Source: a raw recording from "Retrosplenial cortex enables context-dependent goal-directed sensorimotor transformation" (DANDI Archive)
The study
Thirsty head-fixed mice learn to lick for water within 1 s of a 3 ms single-whisker deflection, but only during one of two background noises, which alternate every 20 trials. Licking after a 10 ms tone is always rewarded. The collection was made to study how context changes the flow of cortical activity from sensation to movement; calcium-insensitive control mice were also filmed.

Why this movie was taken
It is one unselected recording of many, and may be uneventful. Awake mouse RD041, widefield fluorescence of the left dorsal cortex through the cleared skull; single cells are not resolved. GCaMP6f in layer 2/3 excitatory neurons (line inferred): brighter means more population calcium, but blood volume and movement also alter brightness. One dF/F panel, black -2.6% to white +4.0%, relative to each pixel's 25th percentile; no haemodynamic, motion or bleaching correction applied here. Anterior right, lateral up, midline along the bottom; top right is outside the brain. Pixels 27.8 µm; 15 raw frames averaged per frame, 0.15 s apart. Pink noise (whisker not rewarded). Whisker deflections at 2.9 and 13.0 s, no-stimulus trial at 26.1 s; no lick response in any. Other movements are not listed. Approximate atlas positions (% from left, from top): whisker S1 (36,42), whisker S2 (34,26), whisker M1/M2 (70,81), retrosplenial (43,90).

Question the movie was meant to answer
Does cortical brightness change around the whisker deflections or at other times, and if so where and when?

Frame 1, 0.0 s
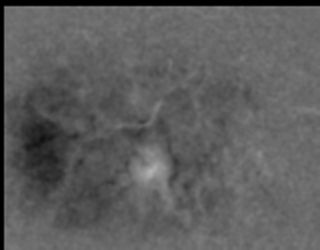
The dorsal cortex is already active in patches before any whisker is touched. GCaMP6f in layer 2/3 excitatory neurons brightens as calcium enters spiking, depolarised cells, so each point sums the activity of many cell bodies and their surrounding neuropil. From other work, a whisker deflection travels through brainstem and thalamus to whisker S1, which quickly recruits S2 and then whisker motor cortex. Whether that activity goes on to drive licking depends on learned context. Here pink noise signals that the whisker is unrewarded, so the experiment probes how far the sensory response spreads when the mouse withholds licking.

At this moment, 2.9 s before the first deflection, a compact focus medial and slightly anterior to whisker S1 is raised, probably in hindlimb or trunk somatosensory cortex. It could reflect posture, limb movement or spontaneous activity, but movements are not listed. Whisker S1, S2 and whisker motor cortex show no comparable focus. Posterior cortex, probably visual areas, sits well below its own baseline, suggesting a quieter population or more light-absorbing blood. Branching vessels stand out against the tissue, so blood volume or slight brain movement contributes, and one frame cannot separate these from calcium.

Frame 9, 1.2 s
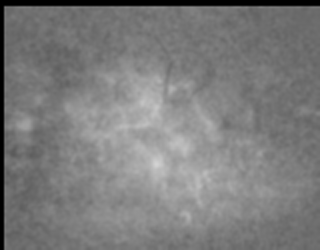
The cortex sinks into a brief low and then switches to broad activation about 1.7 s before the first deflection, so neither can be whisker-evoked. The probable hindlimb or trunk focus is gone by 0.3 s, and most of S1 drops with it to about 1% below baseline, deeper in probable forelimb and posterior cortex. So fast and widespread a fall suits neurons pausing together as GCaMP6f releases calcium. A lateral posterior patch, probably near auditory cortex, flickers at 0.3 s and brightens again by 0.8 s.

At 0.9 to 1.1 s, S1 just anterior to the whisker site brightens, perhaps its anterior whisker or upper-lip representation, and medial frontal cortex is mildly raised. By 1.2 s activity spans most of S1, including whisker S1, which climbs about 2% in 0.3 s, with foci at the earlier limb site and just anterior to it, probably forelimb. Whisker motor cortex rises by about 1%, and posterior cortex recovers too.

This rise is faster than blood volume usually changes, and fine lateral vessel texture stays steady, so calcium is the better explanation than brain motion. Self-generated movement or an arousal shift is my best guess.

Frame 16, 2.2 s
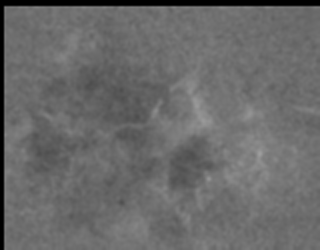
The cortex renews its activation with tongue/jaw and frontal areas in the lead and then collapses, all before the first deflection at 2.9 s. The broad S1 activity dips slightly at 1.4 s. At 1.5 s a strong focus appears in tongue/jaw S1, which climbs by nearly 2% in 0.15 s, and tongue/jaw motor and anterolateral motor cortex rise in the same frame. Whisker S1 and a band through posterior cortex also brighten, so this is a second wave across much of the cortex. All peak by about 1.6 s. By 1.8 s most of S1 has quietened, leaving the orofacial sensory and motor areas standing out. Their joint rise suggests a spontaneous orofacial movement, though none is documented.

A posterior lateral patch, probably near auditory cortex, outlasts the posterior band until about 2.1 s. The orofacial signal fades from 1.8 to 2.2 s, fast enough for spiking to stop and GCaMP6f to release calcium. Probable forelimb cortex, darkening since 1.8 s, and whisker S1 end slightly below baseline. This could mean suppressed firing or delayed blood inflow absorbing light. Whisker S1 is thus low and still changing shortly before the stimulus.

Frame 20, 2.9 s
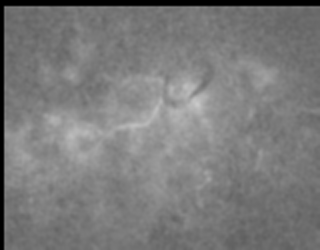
The cortex launches a second spontaneous activation just before the deflection, so the whisker input meets networks already in flux. At 2.4 s posterior, probably visual, cortex dips further. By 2.5 s the dark forelimb territory has refilled as a broad rise spreads through limb S1, and by 2.7 s a strong focus stands behind whisker S1, probably in anterior visual or parietal association cortex. The forelimb refill takes about 0.15 s, which favours a pause in firing over slow blood inflow as the cause of that dip.

An anterolateral frontal patch, probably orofacial motor cortex, joins at 2.7 s, and tongue/jaw S1 brightens at 2.9 s as the posterior focus softens. This resembles the earlier sequence, consistent with another self-generated movement. The vessel crossing the tongue/jaw focus looks dark because blood absorbs light and carries no indicator, just as it did during the previous activation there.

Whisker S1 rises modestly with its neighbours from 2.5 s and shows no separate focus at 2.9 s. That frame covers at most the start of any evoked response, so the test comes next.

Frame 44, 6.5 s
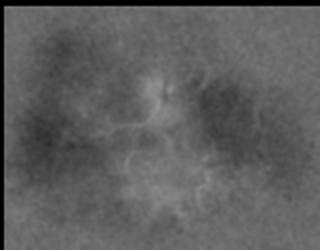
The cortex probably answers the first deflection, on top of its ongoing activity. At 3.0 s, about 0.1 s after the touch at 2.9 s, patches brighten between whisker S1 and S2 and along whisker S1's medial and anterior edges. S2 jumps from about 0.6 to 1.4%, its largest rise relative to its surroundings in any 0.15 s of the recording, and whisker S1 reaches 1.7%. Touch-driven spiking in S1, passed on to S2, would do this. The signal holds at 3.2 s and falls by 3.5 s. Tongue/jaw S1 was already rising, so some of the spread may be spontaneous. Whisker motor cortex hardly changes, which fits the absence of licking.

Two lateral posterior foci outlast this at 3.3 to 3.5 s, probably in auditory cortex. A second broad activation at 4.5 to 4.7 s joins S1, a parietal focus, the area between whisker S1 and S2, and frontal cortex. It comes too late for a 3 ms touch, so self-generated movement is likelier. Activity concentrates in limb cortex, peaking near 5.5 s.

Frontal cortex then falls to baseline by 5.8 s and lower later. Posterior cortex drops about 1% between 6.0 and 6.2 s, a step more like lost firing than blood inflow.

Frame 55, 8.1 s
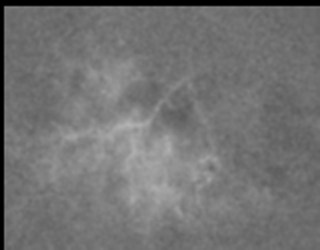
The cortex recovers from its low state in two ways: a slow return of posterior and lateral frontal areas, and brief local bursts. Posterior cortex climbs from its dip at 6.6 s to near baseline by 7.4 s, and lateral frontal cortex follows by 7.8 s. This gradual return fits absorbing blood draining away as well as firing resuming, so it leaves both causes open.

Faster events ride on it. At 7.0 s, a focus in S1 just anterior to whisker S1 and a patch between whisker S1 and S2 brighten together, then fade by 7.2 s. Tongue/jaw S1 hardly takes part. A focus near whisker S2 appears at 7.4 s, dims as lateral frontal cortex rises briefly at 7.8 s, and brightens again at 8.1 s. These look like calcium from spontaneous or movement-related activity, perhaps whisking, since the deflection was over 4 s earlier.

Medial limb S1 stays raised throughout, perhaps from sustained posture or limb input, while small patches between whisker and tongue/jaw S1 dip to or slightly below baseline. The bright vessel beside whisker S1 makes small changes there unreliable.

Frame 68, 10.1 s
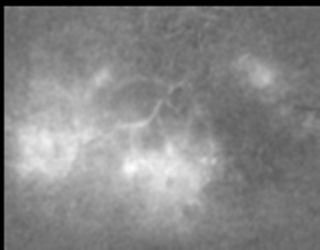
The cortex moves from small, sequential somatosensory events into a strong, widespread activation, about 7 s after the first deflection and 3 s before the second, so neither touch explains it directly. As the focus near whisker S2 fades, probable nose or mouth S1 brightens at 8.7 s. Activity then shifts medially, with a probable forelimb focus at 9.0 s joined by a hindlimb focus at 9.4 s. This order suggests a movement spreading from face to limbs, though none is documented.

Between 9.8 and 10.1 s, limb and trunk S1 ignite together with posterior, probably visual, cortex, a lateral frontal focus and a small patch near S2 or auditory cortex. In other mouse studies, movement and arousal raise activity in visual as well as somatosensory cortex, so a body movement is my best guess. A jump within about 0.3 s, confined to separate areas, favours calcium over blood volume, although fine vessel texture laterally hints at brain motion. Whisker S1 is largely spared, which argues against whisker input as the main driver.

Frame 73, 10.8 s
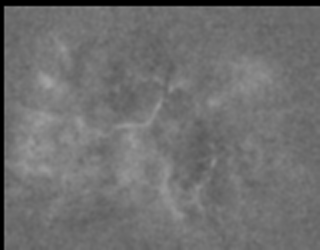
The limb cortex reaches its peak and then shuts down within about half a second, all more than 2 s before the next deflection. By 10.2 s, two strong foci stand in medial S1, probably hindlimb or trunk behind and forelimb in front, and at 10.4 s the activity extends medially. Both reach the display ceiling, so the true peak may exceed +4%.

The areas do not end together. Posterior, probably visual, cortex peaks near 10.2 s and is much weaker by 10.5 s, while limb S1 stays strong before collapsing between 10.5 and 10.8 s. The lateral frontal focus outlasts it slightly. This staggered ending argues against one global brightness artefact; it suggests local populations stop firing at different times as GCaMP6f releases calcium.

Probable forelimb cortex ends back near baseline, still falling, with vessels emerging as the tissue signal drops. Whisker S1 takes only a small part: it rises to about 1.3% at 10.2 s, a third of the limb signal, without a focus of its own, and is back near baseline by 10.8 s. Body movement therefore remains my best guess over whisker input.

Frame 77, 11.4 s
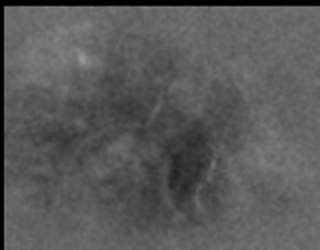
The somatosensory cortex sinks into a deep low phase after its limb burst, about 1.6 s before the next deflection. Probable forelimb cortex darkens steadily from 10.9 s and is deepest by 11.3 to 11.4 s, at about -1.3% and roughly a second after its peak. Two processes could do this. Its neurons may have fallen silent, since the fall runs on without a break from the end of the burst. Blood inflow may also absorb light: in uncorrected imaging of awake mice, the GCaMP signal peaks first and then dips below baseline as the haemodynamic response peaks (PMC5003860). Probable hindlimb or trunk cortex, equally active before, falls much less and keeps a faint signal around 11.1 s, perhaps because residual calcium offsets absorption there.

The low signal spreads to face S1, whisker S1 and posterior cortex, so the next touch may arrive on a depressed baseline.

Meanwhile a lateral focus behind whisker S2, probably in auditory cortex, brightens at 11.1 to 11.3 s and dims by 11.4 s. This brief local rise suits calcium; its trigger is unknown.

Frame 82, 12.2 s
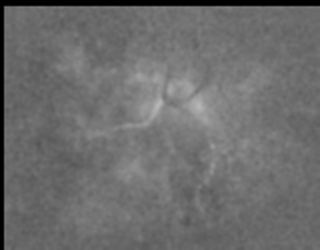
The cortex leaves its low phase in steps and moves into another face-area activation, about 0.8 s before the second deflection. Posterior, probably visual, cortex first plunges at 11.6 s while probable forelimb cortex is still dark. Forelimb cortex then returns almost to baseline by 11.7 s, and posterior cortex follows by 12.0 s. The forelimb refill, about 1% within 0.15 s, is too fast for blood to drain away, so paused population firing that ends abruptly probably explains most of its dip.

As firing probably resumes, the hindlimb or trunk focus rises from 11.7 to 11.8 s, alongside an anterolateral frontal focus, probably orofacial motor cortex. Both fade as tongue/jaw S1 lights up at 12.2 s, a sequence compatible with self-generated movement. Vessels crossing this focus sharpen its edges. Whisker S1 sits slightly above baseline, so the depression of the previous second has lifted before the next touch.

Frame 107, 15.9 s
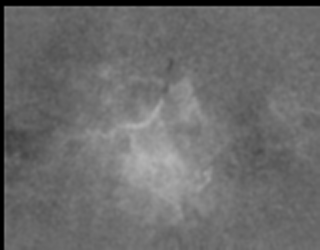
The cortex most likely answers the second deflection. In the frame from 12.9 to 13.05 s, which contains the touch at 13.0 s, whisker S1 and a patch toward S2 light up as neighbouring cortex dims. Whisker S1 gains about 1%, its largest rise relative to its surroundings in any 0.15 s of the recording, as expected when thalamic input makes it spike and excite S2. At most 0.1 s of that frame follows the touch, so a spontaneous start cannot be excluded.

Tongue/jaw S1 and motor cortex fall as whisker S1 rises. Trained mice in a related task suppress orofacial cortex just after whisker touch (PMC8285666), though here the area was already fading. By 13.2 s S2 peaks at about 1.2% and activity spreads medially into limb S1. Whisker S1 and S2 return to their earlier level by 13.5 s, and whisker motor cortex barely changes, so little activity reaches the frontal cortex while the mouse withholds licking.

Activity then keeps moving. Tongue/jaw S1 recovers by 13.7 s, probable auditory and hindlimb or trunk cortex stand out at 14.0 s, then a focus behind whisker S1 at 14.7 s. Limb S1 activates broadly by 15.9 s, too late for a 3 ms touch, so body movement is my best guess.

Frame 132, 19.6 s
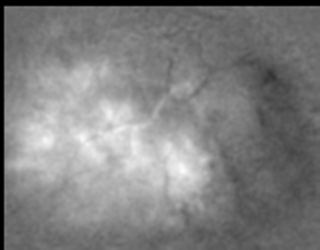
The cortex passes through a short quiet spell with small local events, then enters one of its broadest activations so far, more than 6 s after the last touch and so not plausibly driven by it. Limb S1 fades from 16.2 to 16.6 s as a small posterior, probably visual, focus comes and goes. Tongue/jaw sensory and motor cortex dip at 16.8 to 17.1 s. Limb S1 then rises again to about 1% at 17.2 s, paired foci follow in posterior, probably visual and parietal, cortex at 17.4 s, and tongue/jaw S1 flickers at 17.9 s.

From 18.8 s probable auditory cortex and a patch behind whisker S1 brighten, and at 19.1 s tongue/jaw S1 activates, reaching toward frontal cortex. Whisker S1 gains its own bright patch at 19.4 to 19.5 s, just before visual, parietal and limb cortex ignite at 19.6 s, strongest in probable forelimb S1. No such whisker patch accompanied the 10 s burst, so self-generated whisking may precede a body movement; neither is documented.

Anterolateral frontal cortex falls as posterior cortex rises, while whisker motor cortex stays nearly level. Reduced firing could explain this, but sharpened vessels suggest brain motion is beginning to contribute.

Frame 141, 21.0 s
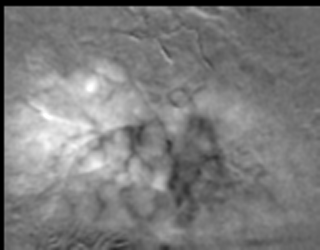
The limb cortex reaches its strongest visible activation and then shuts down, while posterior and whisker cortex stay active. At 20.1 s, probable forelimb and hindlimb or trunk S1 merge above the +4% display ceiling, more than 7 s after the last touch. By 20.4 s the signal is breaking up, fast enough to suggest falling firing and calcium leaving GCaMP6f; small hindlimb or trunk foci last until 20.6 s. Whisker S1 holds at about 2% until 21.0 s, and a compact focus behind it, toward auditory cortex, flares at 20.4 s. Whisking during a body movement would fit, but is not documented.

Probable forelimb cortex then darkens, and by 21.0 s a branching low signal separates brighter patches of S1. Its vessel-like pattern, about 0.9 s after the peak, favours blood inflow here, perhaps with paused firing.

Posterior, probably visual, cortex fades more slowly, and anterolateral frontal cortex recovers above baseline by 20.6 s. From 20.4 s, paired bright and dark vessel edges laterally and ripples near the midline show that the brain shifted. This strengthens the case for body movement but makes small patches less trustworthy.

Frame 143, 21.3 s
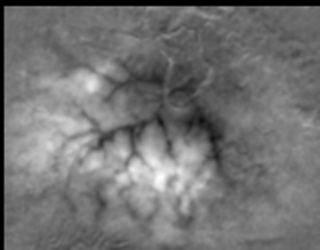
The limb cortex reactivates within about 0.3 s, more than 8 s after the last touch. Probable forelimb S1 begins filling in at 21.1 s, then brightens sharply with hindlimb or trunk S1 by 21.3 s, by about 2% in a single 0.15 s step. This speed and regional pattern suit renewed population firing and calcium entry, perhaps from another body movement.

The branching vessels stay dark, or darken further, as the tissue between them brightens. Blood volume is therefore probably still raised after the 20.1 s burst, so calcium and haemodynamic signals now overlap in the same area. New calcium can outweigh absorption without any blood draining, so this refill does not tell whether the preceding dip came from blood or from paused firing.

Face S1, probably tongue/jaw, darkens from 21.1 s and is already below baseline at 21.3 s, and whisker S1 drops toward baseline, so this activation is limb-centred rather than whisker-led. Posterior, probably visual, cortex fades slowly. Shifting vessel edges laterally mean some brain motion persists.

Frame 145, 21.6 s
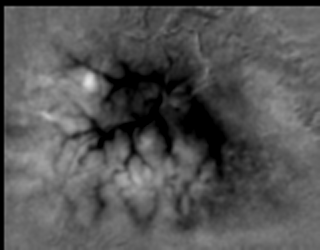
The limb cortex ends its second burst abruptly while a deep low phase takes over whisker and face S1, more than 8 s after the last touch. Forelimb and hindlimb or trunk S1 are still strong at 21.5 s, then lose most of their signal by 21.6 s. Posterior, probably visual, cortex dims with them, so firing has probably dropped across several areas as calcium leaves GCaMP6f.

Whisker S1, the area near S2 and face S1 fall below baseline, with parts reaching the -2.6% display floor. The low signal is deepest along the branching vessels and broadens around them, about 1.5 s after the 20.1 s peak. This favours blood inflow and vessel dilation, but the sudden final step suggests paused firing, brain motion or both add to it; lateral vessel edges sharpen again at 21.6 s. Frontal cortex, including whisker motor cortex, joins the last step and falls to about -1.1%, roughly half the depth reached in face S1.

The compact focus behind whisker S1 persists, and posterior cortex stays about 1% above baseline, so the drop is not uniform.

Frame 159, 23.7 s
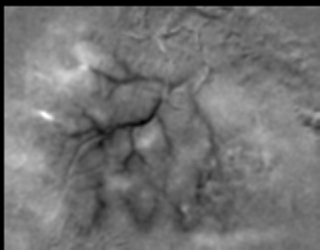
Whisker and face S1 reach their deepest low at about 21.9 s, then recover over nearly 2 s, far more slowly than the earlier calcium bursts. Much of whisker S1 and the area near S2 reaches the display floor, so the true depth is hidden. From 22.4 s the low signal retreats from tissue into the branching vessels, which narrow until mainly thin branches remain at 23.7 s. This pattern now makes raised blood volume, followed by vessel constriction and drainage, the main explanation for the low; reduced firing probably contributed to its abrupt onset.

Local activity continues during recovery. The compact focus behind whisker S1 fades by 21.9 s, then a limb S1 patch brightens at 22.6 to 22.9 s, probable forelimb S1 at 23.4 s, and the limb patch again at 23.7 s with probable auditory cortex. These brief, shifting rises suit spontaneous or movement-related calcium, over 9 s after touch. A midline streak peaking near 22.4 s more likely reflects the sinus or brain motion.

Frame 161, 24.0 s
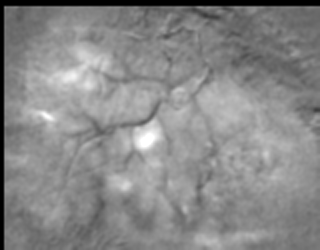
The limb cortex launches a new focal activation inside a rise that covers most of the imaged cortex, 11 s after the last touch and 2 s before the no-stimulus trial. The limb S1 patch already raised at 23.7 s strengthens at 23.9 s and nears the display ceiling at 24.0 s. It stays compact, with a weaker medial, posterior companion probably in trunk or parietal cortex. This local rise within 0.3 s suits calcium entering a population of spiking neurons, perhaps from limb movement or a posture change.

Probable auditory cortex also brightens, and by 24.0 s its activity has several foci reaching toward whisker S2. Whisker S1 overshoots baseline to nearly 2% without its own focus, and face S1 and lateral frontal cortex reach about 1.5%, while posterior, probably visual, cortex stays near 1.3%. A shift in arousal could lift so many areas together.

The dark vessels fade together with the rise in surrounding tissue. Vessel drainage probably continues, but this quick final step suggests resumed firing contributes too. Lateral vessel edges sharpen again at 23.7 to 24.0 s, so brain motion may add to the widespread part of the rise.

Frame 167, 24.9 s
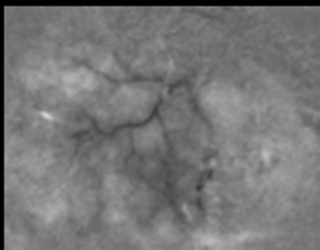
The limb activation peaks at about 24.1 s within a cortex-wide rise, then ends within half a second. The main focus enlarges, and a second patch appears just behind it across a thin vessel, so the two may be one active population divided by absorbing blood. Whisker S1 climbs with them to about 2.6% at 24.3 s, its highest level in the recording so far, yet forms no separate focus, and whisker motor cortex reaches 1.6%. Posterior lateral cortex, probably visual, joins strongly at 24.1 to 24.3 s, and its foci are nearly gone by 24.6 s. With no touch for 11 s, a self-generated movement or arousal shift remains my best guess.

As firing probably falls and calcium leaves GCaMP6f, limb S1 fades from 24.3 s; probable auditory cortex declines more slowly. Medial limb cortex, including tissue anterior to the focus, sinks progressively to baseline and locally below it by 24.9 s as the branching vessels darken again. This gradual decline, under 1 s after the peak, fits early blood inflow added to reduced firing. Whisker S1 falls back to about 0.8% without its own focus, about 1.2 s before the no-stimulus trial.

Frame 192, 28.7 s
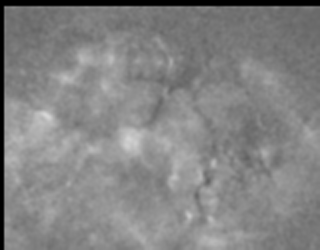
The limb cortex sinks into a roughly 2 s low, then reactivates without any touch. Probable auditory cortex and the area beside S2 flare at 25.4 s, and by 26.1 s medial limb cortex and a zone behind whisker S1 have fallen below baseline. The fall began at about 25.7 s, so the no-stimulus trial did not cause it. Whisker S1 stays flat near 0.3% across that onset, and neither it nor S2 shows a step up, as expected with no whisker input.

The posterior zone largely recovers by 26.7 s, suggesting a brief firing pause. Medial limb cortex refills gradually until 28.1 s. About 2 s after the 24.1 s peak, this slow, diffuse low suits blood in small unresolved vessels plus reduced firing; the larger branches fade meanwhile, so their dilation alone cannot explain it.

By 28.7 s a compact limb focus ignites with patches in probable auditory cortex and near S2, as tongue/jaw sensory and motor cortex lose their 28.1 s rise. Whisker S1 rises mildly but has no distinct focus, so a limb movement is a likelier trigger than whisking.

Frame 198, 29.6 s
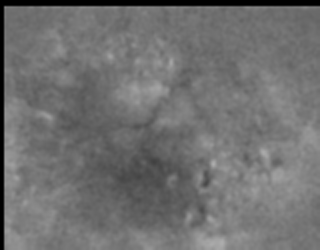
The limb activation ends within about 0.3 s, and medial limb and trunk cortex sinks into another low. The compact focus fades by 28.9 s, as expected when firing stops and GCaMP6f releases calcium; probable auditory cortex fades with it. Tissue medial and anterior to the focus is already darkening at 28.8 s, before blood inflow caused by this burst would be expected, so reduced firing probably starts the low. It then deepens and broadens until 29.6 s, reaching behind whisker S1, which fits inflow adding to it. The branching vessels pale rather than darken from 28.8 to 29.3 s, so any added blood is probably in smaller vessels.

The loss is regional: probable face S1 stays mildly raised until 29.3 s before dimming, and a patch in S1 just anterior to whisker S1 brightens to about 1% between 29.4 and 29.6 s. Whisker S1 itself stays near 0.4% and S2 near 0.5%, so the patch is not in the place where a whisker deflection would be expected to act first. With no touch for over 16 s, spontaneous activity or movement of the anterior whiskers or face could explain it.

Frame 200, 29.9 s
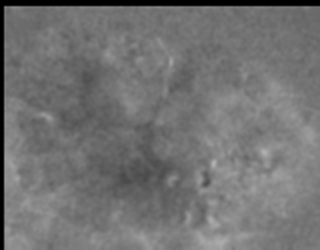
The patch anterior to whisker S1 switches off within about 0.3 s: its anterior part has halved by 29.7 s, and by 29.9 s it is nearly level with its surroundings. A loss this quick suits firing stopping and calcium leaving GCaMP6f, as after a brief spontaneous event or facial movement; drifting blood volume would be slower. Whisker S1 proper stays at 0.3 to 0.5% throughout, so the event touches the edge of the whisker map at most and does not mimic a response centred on whisker S1 and S2.

Medial limb and trunk cortex stays low, but the low retreats slightly from its anterior and medial edges by 29.9 s, perhaps because firing is resuming or blood is draining. Cortex anterior to it, probably forelimb and face sensorimotor areas, rises mildly and diffusely, while a zone behind whisker S1 toward S2 stays dim. A vessel beside face S1 gains a thin bright edge, so slight brain motion may contribute there.

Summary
Layer 2/3 excitatory neurons admit calcium when they spike, so GCaMP6f brightness sums local population activity, while blood volume and brain motion also alter the signal. In this mouse the dorsal cortex was rarely still. Limb S1 was its most frequent centre, with bursts near 1.2, 5.5, 10.2, 16.0, 20.1, 21.3, 24.1 and 28.7 s, several recruiting posterior, probably visual, cortex. Tongue/jaw S1 and frontal cortex activated together at 1.5 to 1.8 s, suggesting orofacial movement, and a cortex-wide rise at 24.0 to 24.3 s suggests movement or arousal; neither was recorded. Lows often followed. Some refilled within 0.15 to 0.3 s, suggesting that paused firing had ended. After the double burst at 20 to 21.5 s, whisker and face S1 sank to the display floor near 21.9 s and recovered over nearly 2 s as dark vessels narrowed, suggesting raised blood volume. A GFP control mouse shows a shallower low with dark vessels after licking, so such lows need no calcium. It also brightens by up to 3% in 0.15 s during licking, so the rises with shifting vessel edges from 20 s on are less certain than the earlier ones.

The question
Yes, modestly around the touches, and more strongly at other times. After the 2.9 s deflection, at 3.0 to 3.2 s, S2 doubles to 1.4%, its largest local rise in the clip, and patches brighten around whisker S1, on top of activity already under way. Around the 13.0 s deflection, whisker S1 jumps by about 1%, its largest local rise, and S2 peaks at 13.2 s as activity spreads into limb S1. Whisker motor cortex barely changes in either trial. The no-stimulus trial at 26.1 s shows no such step. These are probably evoked responses, but local rises almost as large occur without touch at 4.5 and 19.5 s, and the second begins in the very frame containing the touch. The largest changes, in limb and posterior cortex, are not touch-locked. Two trials in one context cannot show an effect of context.

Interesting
1. Limb S1 and posterior cortex burst together at 10.1 and 19.6 s, but whisker S1 formed its own patch only before the second, at 19.4 to 19.5 s. Different movements may recruit different sensory maps. Confidence is moderate for the pattern, low for the cause. Test it by aligning many bursts to body, face and whisker video.

2. The vessel beside whisker S1 is brighter than the tissue around it by 0.7 to 0.9% at 8.1 and 15.9 s, but darker by 1.2% at 21.0 and 23.7 s, and this fades only slowly, to 0.2% by 29.9 s. Dilation may outlast neural activity by several seconds. Confidence is moderate, since the brain moved from 20.4 s and some displaced edges remain to the end. Test it with reflectance imaging, vessel-diameter measurements and the calcium-insensitive controls.

3. Medial limb cortex begins darkening at 28.8 s as its burst ends, while larger vessels pale. Inhibition or an abrupt loss of drive may start the low before blood in small vessels deepens it. Confidence is low. Test it with haemodynamic correction and simultaneous electrical recording of excitatory and inhibitory neurons.

